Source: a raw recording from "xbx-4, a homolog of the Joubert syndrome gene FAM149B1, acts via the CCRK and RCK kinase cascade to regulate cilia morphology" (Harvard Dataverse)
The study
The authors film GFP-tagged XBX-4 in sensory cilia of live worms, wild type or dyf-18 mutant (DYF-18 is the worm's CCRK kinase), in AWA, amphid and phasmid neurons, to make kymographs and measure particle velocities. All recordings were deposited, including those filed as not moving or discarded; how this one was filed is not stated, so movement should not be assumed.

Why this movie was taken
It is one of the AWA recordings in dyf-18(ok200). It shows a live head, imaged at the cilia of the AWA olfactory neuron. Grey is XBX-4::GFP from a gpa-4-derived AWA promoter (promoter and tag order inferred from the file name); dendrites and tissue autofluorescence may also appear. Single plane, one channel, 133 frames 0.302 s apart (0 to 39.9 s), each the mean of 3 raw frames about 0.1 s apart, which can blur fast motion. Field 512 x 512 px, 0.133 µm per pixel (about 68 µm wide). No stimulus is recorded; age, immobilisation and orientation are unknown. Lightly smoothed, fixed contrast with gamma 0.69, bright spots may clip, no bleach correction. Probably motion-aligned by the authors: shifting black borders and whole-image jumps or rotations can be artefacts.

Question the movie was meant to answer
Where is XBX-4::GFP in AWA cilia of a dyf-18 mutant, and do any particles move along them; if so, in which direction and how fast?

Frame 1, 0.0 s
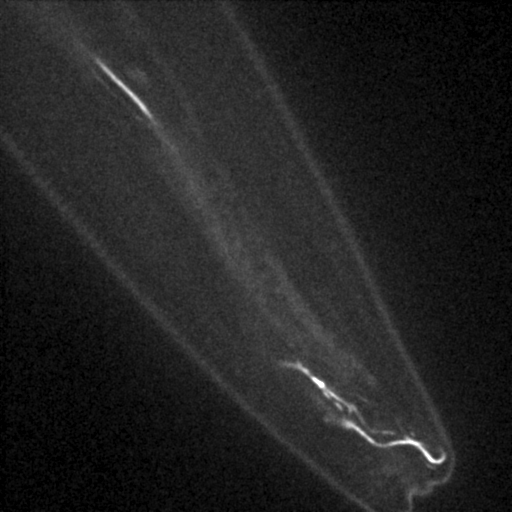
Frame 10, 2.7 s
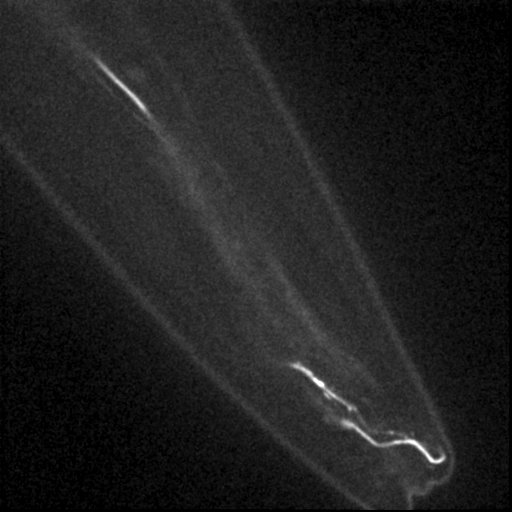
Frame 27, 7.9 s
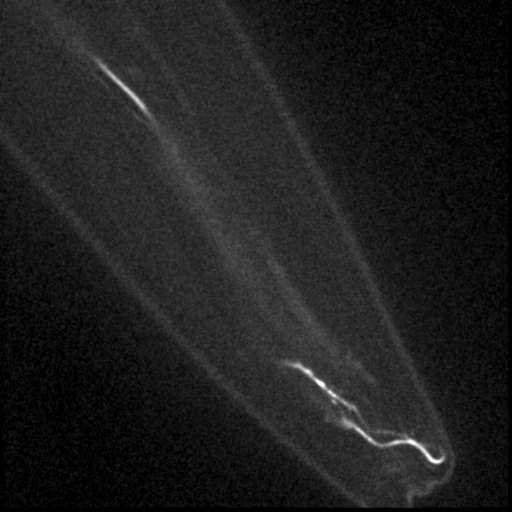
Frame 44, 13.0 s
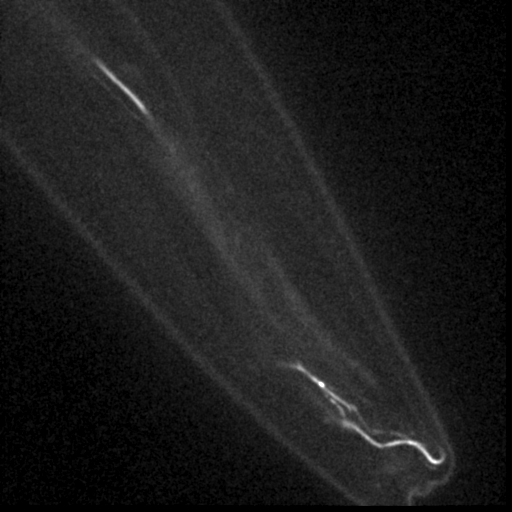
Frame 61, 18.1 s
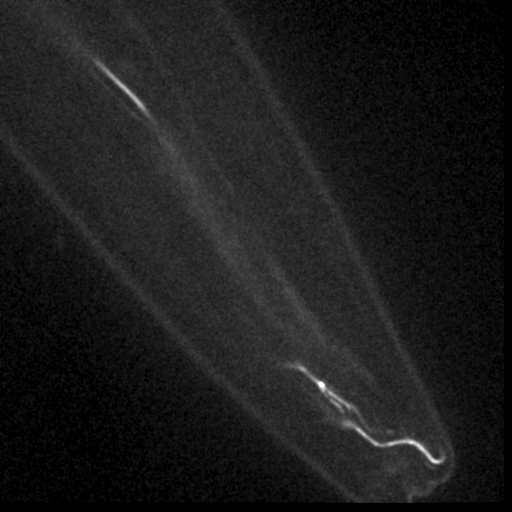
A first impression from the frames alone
Two outgoing XBX-4 streams part at the filament's rear end, one toward the nose and one toward the tail. In the frames and measured runs, XBX-4::GFP moves noseward in the filament (about 0.75-0.8 µm/s) and tailward on the side strand (mostly 0.6-0.75 µm/s), and both streams start at the same broadened, out-of-focus end. From other work, IFT starts at the ciliary base and moves outward at about 0.75-0.8 µm/s in middle segments. Inference: the base lies at this end, and the dyf-18 AWA cilium sends one branch to the nose while others curl back toward the tail. If so, 'tailward' does not mean retrograde here, and kymographs scored by body axis would mislabel outward runs as inward.

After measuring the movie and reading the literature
Cilium cargo leaves one spot in opposite directions
In one worm lacking the kinase DYF-18, a tagged cilium protein moves away from one spot in the AWA sensory ending in two streams, one toward the nose and one toward the tail, so tailward motion on that strand is more likely outward than returning transport.

AWA is an odour-sensing neuron in the worm's head, with an elaborately branched cilium. Cilia are supplied by intraflagellar transport (IFT): outward trains start at the base, and return trains come back. The base must therefore be known before a moving particle is called outgoing or returning. In this recording no marker shows it, and one plane cannot exclude that two cilia overlap.

What is seen, in one animal: XBX-4::GFP moves along a filament to the nose and along a side strand toward the tail. Above a strict noise threshold, 7 of 7 filament tracks go noseward and 5 of 5 side-strand tracks tailward, consistently through the movie. The streams meet in a lambda at the hazy end, where direction flips within about 1 µm. Median speeds are 0.74 and 0.70 µm/s. Return tracks of similar brightness would have been detected; dimmer ones might be missed. Jitter is under a pixel, and neither alignment nor frame averaging can drive two strands in opposite directions.

The interpretation is partly supported. Published middle-segment speeds are 0.75-0.79 µm/s outward and 1.13-1.35 µm/s returning (PMC3112216), so the side strand is better matched by outward transport, although some tracks reach 0.95-1.0 µm/s. A base at the hazy end is the simplest inference: it is broadened and joined to a dim knob. But departures into the two strands are uncorrelated. One base with independent tracks, or two neighbouring AWA bases, would both give that. One cilium with two branches is inferred, not shown.

The hazy end is also not unique. A thin strand beside the filament carries tailward trains at 0.76 µm/s from a point near mid-filament, and a further stretch runs tailward at 1.22 µm/s, a speed that fits either direction of IFT. I could not show that filament particles enter the thin strand.

None of five other movies repeats the divergence. dyf-18_021 is tailward-biased in its middle (9 against 1) but mixed at its rear (7 against 5), at ambiguous speeds. Two dyf-18 movies move too much to test. Wild type 047 has a tailward-pointing branch without resolvable tracks, so a link to loss of DYF-18 is untested.

The source paper could not be opened and the record is silent. The nearest paper opened, PMC9391949, says that losing dyf-18 elongates cilia and discusses AWA branching, without transport. The practical point is narrow: on such strands, body-axis scoring may mislabel outward runs. A transition-zone marker, dendrite fill and z-stack would decide it.

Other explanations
1. Left and right AWA cilia with nearby bases overlapping in projection. For: two AWA neurons, several strands in view, uncorrelated departures. Against: the two processes appear to meet at one end. About 0.35; the tailward stream would still be outward.
2. Tailward stream is return transport toward a tailward base. For: usual orientation, some tracks near 1 µm/s. Against: median 0.70 µm/s, no outgoing tracks on that strand (0 of 5), and flow would begin where the filament begins. About 0.1 for the side strand. Not excluded for strand B (1.22 µm/s) or dyf-18_021 (rear about 1.05, middle about 1.4 µm/s).
3. Transport in an ectopic branch of the base compartment or a dendritic branch, not an axoneme. Such branches are reported (PMC11593760; PMC9391949 legend). Against: steady one-way trains at IFT speed. About 0.1.
4. Drift, frame averaging or alignment artefact. A 3-frame mean blurs a 0.75 µm/s particle by about 0.2 µm but cannot reverse it, and alignment moves both strands together. Under 0.01. Projection, by contrast, could create the apparent meeting point: that is rival 1.
5. Filament doubles back at the hook to make the thin strand: no arrival-departure correlation (p=1.0); not supported, not excluded.

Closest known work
Nearest opened: PMC9391949, AWA cilia with a membrane marker in related mutant backgrounds; states that loss of dyf-18 or dyf-5 elongates cilia and that DYF-5 inhibits AWA elongation and promotes branching. Same neuron and allele; static, no transport direction. Left as new: transport direction on a tailward process in one dyf-18 animal.
PMC3112216 (passages): IFT speeds by direction; the yardstick, not AWA or dyf-18.
PMC11593760 (passages): AWA IFT analysed only in the proximal stalk; ectopic base branches on IFT loss. No opposing outgoing streams in the passages read.
PMC13126320 (passages): cites XBX-4 as regulating AWA cilium shape; no transport in the passages read.
Maurya et al. 2019 on dyf-18/dyf-5 AWA branching was not found and not read; it may show backward-curling cilia.

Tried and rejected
Paired departures from the hazy end: none. Filament particles turning into the thin strand: not shown (p=0.16, wrong-sign lag), although the same test finds filament continuity (r 0.62 at +1.81 s, none of the shifted controls as high). Handover at the blob from side strand or strand B: not shown (p=0.18, 0.52). Return loop at the hook: not shown. First registrations of 021, 042 and 043 were inadequate; template matching rescued only 021. My first reading of 021 as almost purely tailward was wrong for its rear stretch. Short-block speeds collapsed to the scan limit and were replaced by a bootstrap. A slow run on the distant rod, about 0.35 µm/s by eye, was not pursued.

